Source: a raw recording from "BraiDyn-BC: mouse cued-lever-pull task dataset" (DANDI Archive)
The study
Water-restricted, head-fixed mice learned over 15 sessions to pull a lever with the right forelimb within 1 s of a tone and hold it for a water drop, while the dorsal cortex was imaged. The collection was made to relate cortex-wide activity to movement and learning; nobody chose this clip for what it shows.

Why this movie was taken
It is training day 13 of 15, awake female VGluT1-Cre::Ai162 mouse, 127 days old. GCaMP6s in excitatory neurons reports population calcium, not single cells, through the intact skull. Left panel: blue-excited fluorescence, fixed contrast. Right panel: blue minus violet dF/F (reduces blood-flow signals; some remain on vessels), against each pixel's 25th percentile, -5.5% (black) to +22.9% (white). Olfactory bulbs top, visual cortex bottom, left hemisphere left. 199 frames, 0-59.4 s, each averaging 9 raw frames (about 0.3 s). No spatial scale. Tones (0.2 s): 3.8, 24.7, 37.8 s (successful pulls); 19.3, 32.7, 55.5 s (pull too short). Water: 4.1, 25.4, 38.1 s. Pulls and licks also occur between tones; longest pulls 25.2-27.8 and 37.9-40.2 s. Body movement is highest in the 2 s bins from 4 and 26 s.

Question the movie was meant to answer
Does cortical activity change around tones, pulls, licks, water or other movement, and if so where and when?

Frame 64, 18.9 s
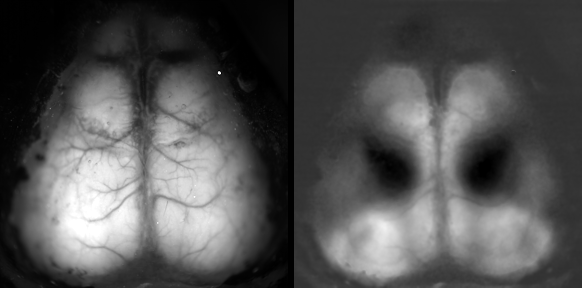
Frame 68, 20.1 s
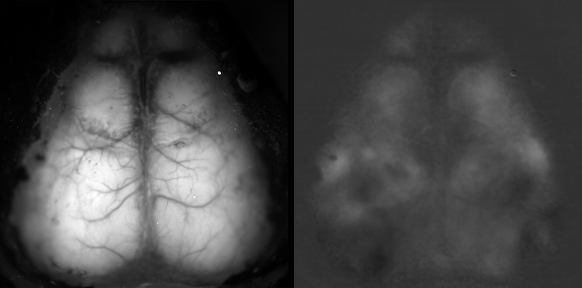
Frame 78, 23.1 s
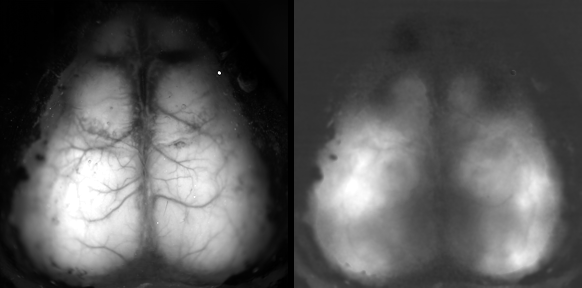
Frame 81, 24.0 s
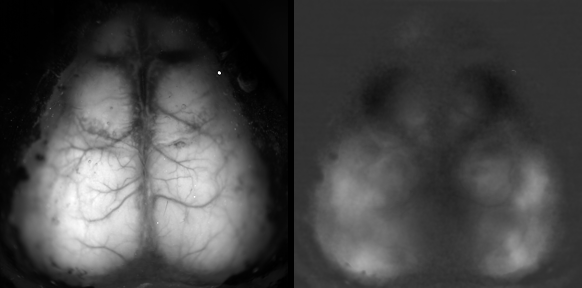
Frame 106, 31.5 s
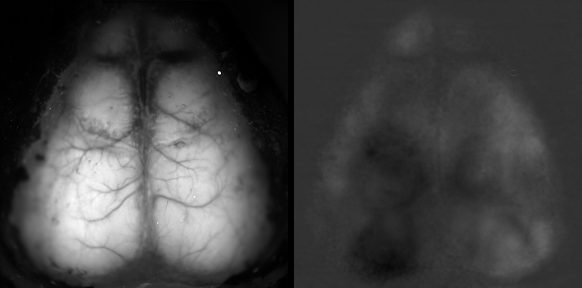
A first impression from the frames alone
The divided state before uncued right-forelimb pulls is lopsided, with left posterior cortex quieter than right. Seen: at 13.5 s and 45.6 s, about 0.4 s before uncued pulls, medial frontal bands are active, but a low strip lies across left posterolateral cortex and right visual cortex is the brighter side. The notes record right visual cortex active largely alone at 50.1 s, 0.5 s before another uncued pull. The states around 3.0, 18.9, 31.8 and 37.2 s, before tones, have near-matched visual areas and lack this strip. Inference: what the notes treat as one state may be two, a symmetric still state and a self-initiated preparatory state that lowers posterior cortex opposite the pulling limb. Only three cases exist.

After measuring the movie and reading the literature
Lopsided visual cortex is not specific to uncued pulls
Left visual cortex was dimmer than right before all 3 uncued pulls that followed a quiet spell in this clip, but across six clips from 3 mice only 7 of 33 such strong dips came within about a second of a pull, and in the same mouse's two other sessions cued pulls were preceded by the imbalance at least as much as uncued ones.

What could not be tested comes first: no eye, whisker, posture or separate violet data were available, so the cause of any imbalance is unknown. The test the claim most needs, uncued against cued pulls in other sessions, was run and came out against it.

A head-fixed mouse waits in darkness for a tone to pull a lever with its right paw. While still, its cortex often shows bright medial frontal and visual areas and dark limb cortex. The first reader proposed that this state is lopsided, left posterior cortex quieter, before self-started pulls but not before tones.

The imbalance is real. Left minus right visual signal was -2.9, -5.5 and -7.3% before the three uncued pulls that followed quiet. It survives region and midline changes and appears in raw blue fluorescence (r 0.96). At 13.5 s only the strip, not visual cortex, is lopsided. The strip is equally low before the 37.8 s tone (0.8 left, 6.0 right), and visual cortex is left-brighter before the 3.8 and 19.3 s tones.

It is not specific. Strong left-low episodes were followed by a pull within about a second in 7 of 33 cases over six clips (3 of 8 in this one; none of 9 in two clips of a mouse that made one pull), and 38 episodes went the other way. The divided state's strength does not predict imbalance (r 0.06). In the same mouse on days 1 and 3, cued pulls show more visual imbalance (-2.36, 5 of 6) than uncued (-0.67, 6 of 8). In another mouse the strip has the opposite sign.

Plain coincidence is not the whole story either. In this mouse the strip is lower on the left before quiet-preceded pulls of either kind: 8 of 9 on day 13, 10 of 14 on held-out days, mean -1.10% against +0.40% in quiet spells without a pull. Visual cortex agrees on held-out days (-1.39%, 11 of 14), mainly day 1. These tests were unplanned, controls overlap, maps differ between sessions, and it is one mouse. Tones come only after 3-4 s without pulls, so waiting and readiness are mixed. If real, it argues against a split by cueing.

Large independent visual swings fit published weak bilaterality in monocular V1 (PMC6510533). Saccades, which drive V1 without retinal input (PMC9534749), are a possible cause; movement tracks the imbalance at rest (r -0.79) but not in the main clip (-0.10). Averaging and baselining cannot create the swings; a one-minute excerpt can create a run of three. The source passages read do not report this; pull-aligned Fig. 7 was not viewable.

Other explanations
1. Self-initiated preparatory state distinct from the pre-tone state: about 4%. For: 3 of 3 in the clip. Against: held-out uncued V -0.67 vs cued -2.36; uncued pulls after 1.5-2.5 s quiet are mixed (10.6 s -1.6, 41.7 s +1.3); wrong strip sign in mouse #87 and in the rest pull.
2. A pre-pull left-low bias in this mouse, cued or not, added to the swings (limb readiness, whisker or body posture, gaze): about 30% as a true regularity in this one mouse. For: strip negative before 8 of 9 pulls (main) and 10 of 14 (held out); lower than in equally quiet no-pull windows (p<=0.001 each day, leave-one-out mean stays -0.86 to -1.48 held out); V also held out, 11 of 14. Against: unplanned, overlapping control windows so p is optimistic; V effect is day 1 (-2.75) with little on day 3 (-0.37, p 0.31) and none for cued pulls on day 13 (+0.68); maps differ between sessions; opposite strip sign in mouse #87 (+2.22, 2 of 9 negative). Waiting time only partly controlled, as tones come after 3-4 s without pulls.
3. Blood-flow, display or saturation artefact: about 4%. Against: raw blue agrees (r 0.96), area-shaped pattern, both signs. The violet channel alone was not available, and raw blue itself contains blood-flow signal, so this agreement is not a full exclusion.

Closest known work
PMC6510533 (opened, passages), nearest: widefield voltage and calcium in mice; ongoing activity is largely bilateral, less so in monocular V1 even on trials without detectable eye movements. Same: partly independent left and right visual cortex while still. Differs: wheel task, no lever pulls, no strip. What is left as new is only a possible pre-pull strip bias in one mouse.
PMC9671502 (opened, passages): self-initiated right-paw lever pulls, upcoming pulls decodable seconds ahead, visual cortex latest. Decoding used bilateral activity; one supplement plots left ROIs; no posterior asymmetry in passages read.
PMC9534749 (opened, passages): direction-selective V1 saccade responses with retina blocked; a possible mechanism, untested here.
PMC9426778 (opened, passages): whisker asymmetry and conjugate eye movement before turns; no cortical imaging.
PMC12307678 (opened, passages): dataset paper.

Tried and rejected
Could not run: gaze, whisker and posture covariates, violet channel alone, whole sessions (only 1 min per session). Came out against the first reader: uncued-minus-tone on held-out sessions, uncued versus cued, divided-state strength versus asymmetry (r 0.06). Came out against plain coincidence: held-out pre-pull V and S and pre-tone V, reported above. Mouse #87 had only 5 quiet control windows, so its matched test is uninformative. The measure does find the visible cases (frames 153, 167, 168 at 0th-2nd percentile). p values uncorrected; many tests.
Processing: each frame averages 0.3 s and GCaMP6s is slow, so fast order within the last 0.3 s is lost and the last frame may touch pull onset; it cannot make opposite left and right changes. Per-pixel 25th-percentile baselines from 1 min shift the zero of left-right by a constant, not its swings. One-minute excerpts could by themselves produce a 3 of 3 run. Searches found no report of an uncued-specific posterior asymmetry.

